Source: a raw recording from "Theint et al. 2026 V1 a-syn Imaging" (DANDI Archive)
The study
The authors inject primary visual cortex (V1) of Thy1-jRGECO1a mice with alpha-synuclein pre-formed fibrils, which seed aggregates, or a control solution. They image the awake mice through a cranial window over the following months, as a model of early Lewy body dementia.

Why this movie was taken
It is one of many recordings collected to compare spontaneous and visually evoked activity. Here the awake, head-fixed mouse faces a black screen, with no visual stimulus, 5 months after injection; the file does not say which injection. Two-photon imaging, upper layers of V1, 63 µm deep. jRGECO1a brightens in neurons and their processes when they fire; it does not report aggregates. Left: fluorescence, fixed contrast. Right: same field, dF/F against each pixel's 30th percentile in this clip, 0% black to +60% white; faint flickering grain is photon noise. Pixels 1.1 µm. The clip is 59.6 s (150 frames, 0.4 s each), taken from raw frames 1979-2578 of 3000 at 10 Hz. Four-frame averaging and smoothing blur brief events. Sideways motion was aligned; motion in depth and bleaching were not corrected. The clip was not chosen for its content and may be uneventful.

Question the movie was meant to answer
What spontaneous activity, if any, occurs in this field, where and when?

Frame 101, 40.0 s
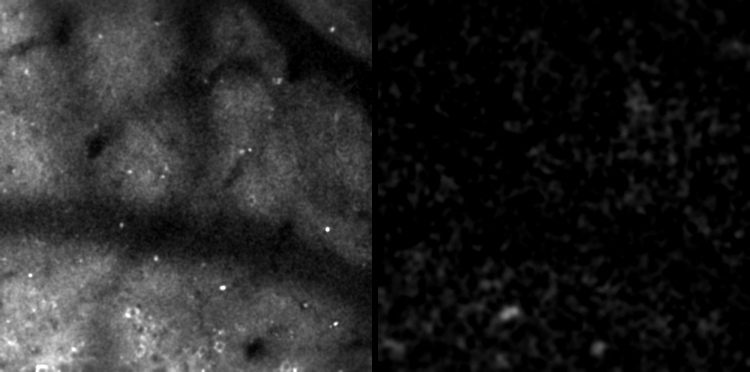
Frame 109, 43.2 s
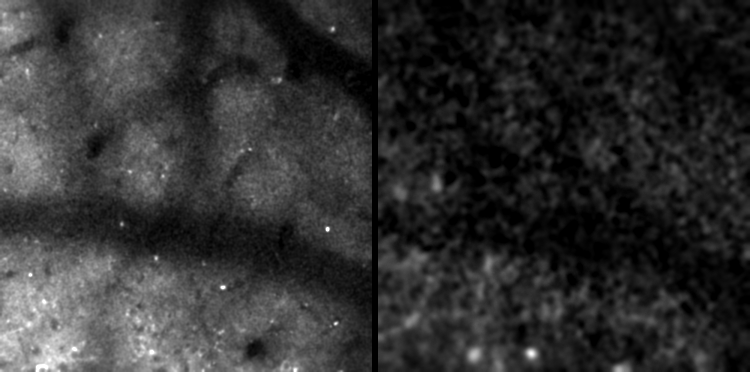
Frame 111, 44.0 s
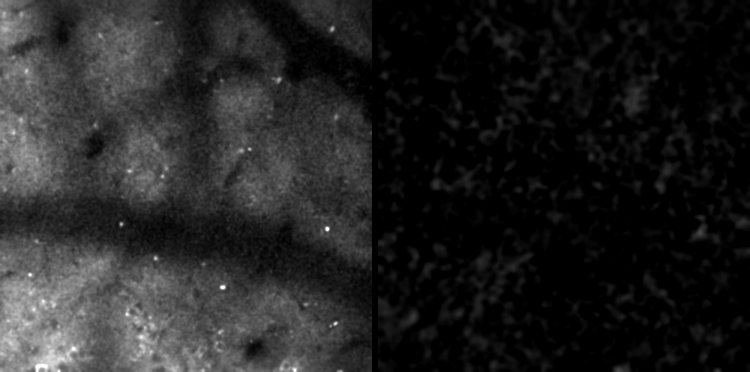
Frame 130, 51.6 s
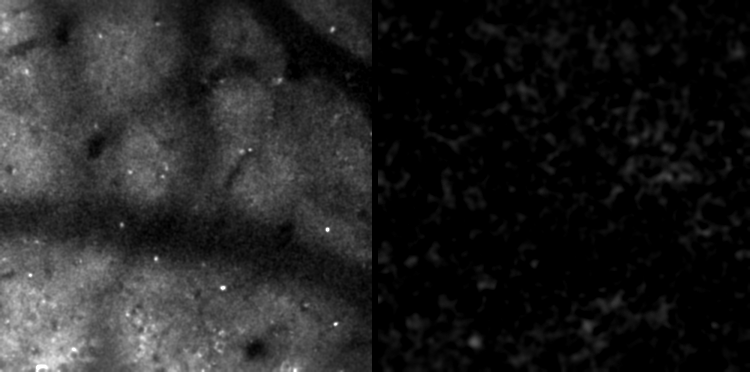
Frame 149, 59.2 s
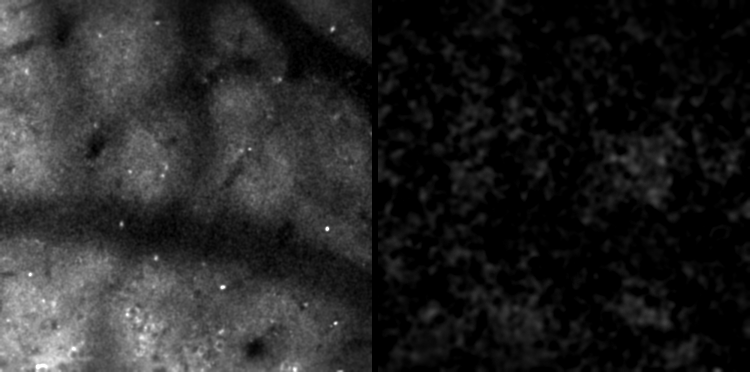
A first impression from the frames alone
A long curved band brightens along a vessel-shadow path, and its upper part lights later than its lower part. Seen: a band about 25-30 µm wide builds from 48.4 s, peaks near 23% at about 49.6 s and is gone by 51.2 s. The part above the vessel lags by about 0.4-1 s, and the whole path exceeds 250 µm. It is wider, smoother and slower than every other local event in the clip. Established: vessels carry no indicator and absorb light, and cortical vessels change diameter spontaneously. Inference: a shadow may have lightened as a vessel narrowed, with the change moving along it. A calcium event in a bundle of processes running with the vessel is the rival reading. If vascular, spontaneous vessel tone is leaking into dF/F at an amplitude comparable to the neuropil signal.

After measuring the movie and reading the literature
A blood-vessel shadow briefly lightens, mimicking brain activity
Once in a one-minute recording, a winding band lying on a dark strip that looks like the shadow of a blood vessel brightened by 10-24% for about two seconds, its upper part starting later than its lower part; a vessel briefly blocking less light is the likeliest cause, but this was not tested directly.

First, the limits. This is one event in one mouse, in 1 of 6 movies. The tests that would settle its cause (a calcium-insensitive channel, labelled plasma, raw 10 Hz frames, running data) could not be run.

Blood vessels above the imaging plane absorb light and leave dim strips in the picture of the neurons beneath. Here a winding band, 19-36 µm wide and followed for about 330 µm, rose from the lower edge of the field, crossed the large dark vessel and continued above it. It brightened by 10-24% relative to its surroundings for about two seconds, reaching more than five robust standard deviations in two frames. Averaging and alignment could blur it but not make it.

The upper part began later: half-rise at 49.66 s against 48.94 s. Both parts ended together, the centroid lag touches zero within noise, and a constant-speed fit is poor. Later onset is seen; travel along the path is not established.

A vessel shadow is the best reading, at about 78%. The traced ridge lies on a dark strip along its length, which random placements seldom do (p=0.004), and the trough partly fills in. The change multiplies existing light, being visible as a ratio over the dark vessel but absent there in absolute terms. The band is smooth and shows no fibres.

Several results count against it or do not help. Split by part, the shadow overlap is p=0.07 below the vessel, where the band is brightest, and 0.03 and 0.02 further up; brightening does not increase with shadow depth. A cruder overlap test gave p=0.22, and a field-wide shadow regression missed the event. A genuine neuropil event scales fine texture in the same way. Neuronal activity along the vessel therefore keeps about 17%.

What the vessel did is inference: narrowing, compression and a stretch poor in red cells look alike through a blurred shadow. The large vessel away from the crossing shows no matching brightening. Dural vessels mostly constrict in locomotion while pial ones dilate (PMC4181491), but behaviour is unrecorded here.

The kind of event is known: PMC12119086 describes a vessel-shaped fluorescence change at locomotion onset with calcium-insensitive GFP. What is left as new is one spontaneous event with unequal onset. A narrow-band detector found none in five other movies while recovering 24 of 25 inserted copies, but none of them shows this vessel. The source article could not be opened. If the reading is right, a superficial vessel can put a 10-24% signal into jRGECO1a dF/F.

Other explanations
1. Calcium event in a bundle of neurites or neuropil strip along the vessel, about 17%. For: jRGECO1a reports it; texture scaling does not exclude it; brightening does not follow shadow depth; shadow overlap below the vessel is only p=0.07. Against: a smooth 19-36 µm ribbon with no filaments, continuous across a large vessel shadow, on a dark strip along its length, with the upper part starting about 0.7 s late, slower than axonal or dendritic conduction (established knowledge). Decisive test (calcium-insensitive channel) not available.

2. Fluorescent material in or above the vessel, under 3%. Against: the absolute change collapses over the dark vessel.

3. Focus or sideways motion, under 3%. For: an alignment step falls at the onset (frames 122/123). Against: the step is common elsewhere, focus is steady, and other vessel shadows do not brighten with it.

4. Noise, under 1%.

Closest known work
Nearest: PMC12119086 (opened, passages), haemodynamic occlusion in two-photon imaging of mouse cortex. Same: awake mouse cortex, including V1; fluorescence changes as vessels dilate or constrict; Figure 4 supplement 3A-B is captioned as a putative vessel shadow at locomotion onset, with calcium-insensitive GFP (figure not seen). Differs, and what is left as new: that is an average over locomotion onsets; here is one spontaneous event in a jRGECO1a recording, with one part of the path starting later.

PMC4181491 (opened): most dural vessels constrict in locomotion (29 vessels, -11.2±5.7%) while pial vessels dilate. Differs: diameters measured directly.

PMC11931294 (opened, passages): fast haemoglobin fall in draining and meningeal veins at locomotion onset; cites sharp vein constrictions in awake mice. Differs: wide-field imaging.

PMC11023696 (opened, passages): vessel shadows in parenchymal fluorescence used to measure vasomotion. Differs: visually driven 0.25 Hz oscillation, no single-vessel two-photon event.

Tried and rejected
Field-wide regression of brightness change on shadow contrast: frames 124-127 at +0.003 to +0.010 (MAD sd 0.013), not singled out. It averages all shadows, so it argues only against field-wide lightening; its strongest frames were 2-5, when the large vessel's region was brighter.

Shifted top-4% map: p=0.22. Replaced, after that result, by the traced ridge (p=0.004); split by part it gives 0.07, 0.03 and 0.02.

Shadow depth against brightening: no positive relation.

Bright-puncta scaling: too scattered (band ratios 0.46-2.63).

Area search in five movies: broad neuropil or cell activity, no sinuous band. Narrow-band detector: main frames 124-126, plus one hit at frame 1 on the large vessel; 0 in the five others, with 24 of 25 inserted copies recovered there.

